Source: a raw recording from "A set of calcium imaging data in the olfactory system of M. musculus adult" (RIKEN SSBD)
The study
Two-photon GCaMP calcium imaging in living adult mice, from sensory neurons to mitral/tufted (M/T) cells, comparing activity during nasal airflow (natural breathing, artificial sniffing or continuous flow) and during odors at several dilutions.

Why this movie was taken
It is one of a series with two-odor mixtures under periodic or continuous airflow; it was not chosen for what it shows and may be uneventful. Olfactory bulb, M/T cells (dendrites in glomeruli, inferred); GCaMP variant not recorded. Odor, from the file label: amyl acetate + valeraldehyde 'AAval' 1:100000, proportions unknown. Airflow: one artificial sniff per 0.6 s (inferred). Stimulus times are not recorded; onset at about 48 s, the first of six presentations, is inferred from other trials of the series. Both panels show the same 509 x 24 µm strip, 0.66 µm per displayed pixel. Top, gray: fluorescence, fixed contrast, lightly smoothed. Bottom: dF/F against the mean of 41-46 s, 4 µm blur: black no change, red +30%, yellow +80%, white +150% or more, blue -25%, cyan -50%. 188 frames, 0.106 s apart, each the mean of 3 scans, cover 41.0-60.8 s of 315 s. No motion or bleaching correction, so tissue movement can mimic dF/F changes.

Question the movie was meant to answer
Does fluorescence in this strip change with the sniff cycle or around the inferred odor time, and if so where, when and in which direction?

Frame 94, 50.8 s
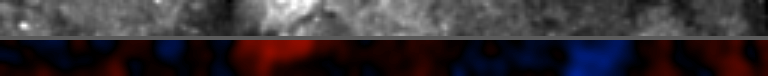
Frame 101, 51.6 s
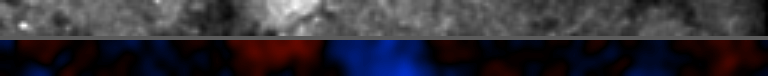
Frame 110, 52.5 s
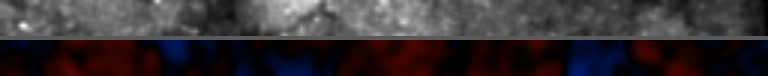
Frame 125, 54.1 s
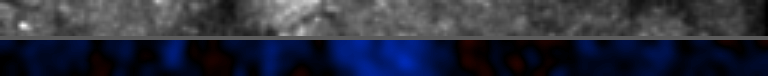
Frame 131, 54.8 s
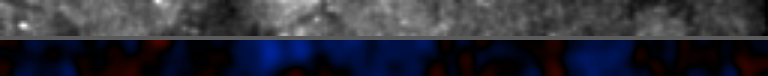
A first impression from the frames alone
A shallow dip of several seconds follows a brief odor-like excitation, and its time course could be vascular rather than synaptic. Frames and notes: M/T tufts are strongly excited from 48.8 to about 50.0 s. They then sit about 4-8% below baseline, with interruptions, until about 55 s, over roughly the same territory. The summary reports a similar dip in companion trials. The excitation lasts just over 1 s and the dip nearly 5 s. Established: sensory adaptation and periglomerular or granule inhibition can lower M/T calcium, and active glomeruli recruit local blood flow over seconds. Inference: extra hemoglobin in dilated surface vessels or capillaries could absorb excitation or emission light and mimic suppression, an alternative the notes do not consider. Similar single-frame lows occur before odor (46.1 and 46.6 s), so the persistence is unusual, not the depth.

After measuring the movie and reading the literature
A glomerulus dims for seconds after smelling
In four of four recordings of one patch of mouse olfactory bulb, about one second of odor response was followed by several seconds of dimming whose fine pattern matched the odor response rather than resting brightness, which suggests falling calcium more than light blocked by blood, although no calcium-insensitive dye was imaged.

What is missing comes first: no inert fluorophore, vessel signal, input signal or drug was imaged, so any cause is inferred. What is seen is one patch in one field, in four trials.

That patch, the second to respond to an amyl acetate-valeraldehyde mixture, brightens for little more than a second and then falls below its pre-odor level. The main movie averages -14.6% at 50.3-52 s and -8.7% at 52-55 s, while pre-odor stretches of 4.7 s never leave baseline by more than about 1%. It recurs in 4 of 4 trials, two without sniff pulses, averaging -12.2±0.9% at 50.5-52 s. Two quiet regions do not fall, though a strip beside the patch drops 4-6% in three of four. Only 1 of 3 strongly excited patches behaves this way consistently. In-plane movement and clipping are excluded. Depth depends on black level: the color panel gives only 3-6%. Averaging three scans cannot create the dip.

The first reader suggested dilated vessels. Absorbing blood should dim structures in proportion to resting brightness; a calcium fall should dim those that carried the response. At fine scale the dip has weight -1.08 on the response map and +0.40 on brightness. Simulated absorption gives about -0.07 and -0.77, simulated calcium loss -0.89 and +0.03. The order holds in 4 of 4 trials, in 15 of 15 analysis settings, and the response slope lies outside all 27 overlapping quiet windows.

Some results do not fit neatly. The fine-scale slopes predict a mean fall of about 14% where 11% is seen, and the positive brightness weight is unexplained. The weak residual at 55-58 s is more brightness-like, as is the first responder's fine pattern, although that patch shows no consistent dip. Part of the responding flank did not dip. The fine-scale test is blind to smooth dimming, and inert GFP does dim in cortex, so a modest vascular part remains possible. Brief photobleaching would also follow the response map, but similarly bright patches do not show it.

The best reading is a local fall in mitral/tufted calcium after excitation, about 78% likely. Whether receptor neurons adapt, interneurons inhibit or output cells hyperpolarize is unknown.

The nearest paper opened, PMC8059884, already reports suppressive and biphasic responses in such glomeruli with falling glutamate. What remains is one more example with a dip several times longer than its excitation. The record carries no paper text and a search did not find the likely source paper, so whether its figure plots the dip is unknown.

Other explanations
(a) Vascular absorption as main cause, about 10%. For: 1.5-3 s after odor onset could fit hyperemia; inert GFP dims under two-photon in cortex (PMC12119086); late residual at 55-58 s and R1's fine pattern are brightness-like. Against: in R2 the fine pattern at 50.4-55 s opposes the absorption simulation; brightness slope is +0.06 where 12% absorption predicts -0.12; no early dip in other excited patches. The fine-scale test ignores smooth dimming, so a modest smooth vascular part is not excluded.
(b) Brief local bleaching or photoswitching of bright calcium-bound GCaMP, or detector undershoot, about 6%. For: would also follow the response map. Against: R1 and the broad patch, also bright, show no consistent dip; trial 17 has under half the response (0.59 against 1.39) but a similar early dip.
(c) Movement, about 4%: in-plane excluded at this size and a horizontal-gradient regressor leaves the result; axial shift cannot be tested directly.
(d) Chance, under 2%: 4 of 4 trials.
Adaptation, synaptic inhibition and intrinsic hyperpolarization cannot be separated.

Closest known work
Nearest: PMC8059884 (opened, passages): glutamate and calcium imaged in M/T glomeruli; suppressive and biphasic responses exist (glutamate biphasic in 26 of 748 glomerulus-odor pairs), and M/T suppression usually comes with falling glutamate. Same: excitation and below-baseline signal in M/T glomeruli. Left as new: a dip of about 5 s after about 1 s of excitation, in one glomerulus, in both airflow modes, with a fine pattern matching the response; not described in the passages I read.
PMC3578271 (opened): odor-inhibited calcium with firing drop, in juxtaglomerular cells, during odor.
PMC6597857 (opened): rare inhalation-linked M/T suppression.
PMC13116878 (opened): airflow-sustained basal glomerular activity.
PMC8275716 (opened): M/T calcium and spike decreases to odor.
PMC5179112 (opened): excitation then inhibition within breathing cycles.
PMC12119086 (opened): hemodynamic dimming of inert GFP, cortex.
PMC8270975 (opened): large vessel dilation in bulb.
PMC5066842 (opened): bulb intrinsic signals largely independent of neurovascular coupling.
PMC4585128 (opened): no passage on post-odor dips matched.

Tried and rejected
First motion script failed (unsupported keyword), rerun in a check. Noise size and skew before versus during the dip did not tell lost transients from a lowered floor. Whole-ROI correlations were set aside because resting and response maps correlate there; replaced by fine-scale regression with simulations and quiet-window and shift nulls. Sniff-locked amplitude in R2: main 0.028 before, 0.017 during (background 0.012); trial 20 0.040 and 0.046, so no consistent loss. Dip against response size, n = 4: responses 1.39, 1.08, 0.82, 0.59; dips at 50.5-55 s -10.5, -11.2, -8.0, -6.2%, suggestive only, and at 50.4-53 s dips are nearly equal. Corrected from the first draft: the left-flank wording, 'controls flat', and the claim that the dip is simply gone by 58 s.
Processing: three-scan averaging (0.106 s) cannot create a seconds-long dip; light smoothing sets the fine-scale limit; 8-bit display and unknown black level affect depth, not sign; the 41-46 s baseline choice cannot explain a fall seen against 46-48.4 s too; the excerpt ends at 60.8 s and hides five later presentations.

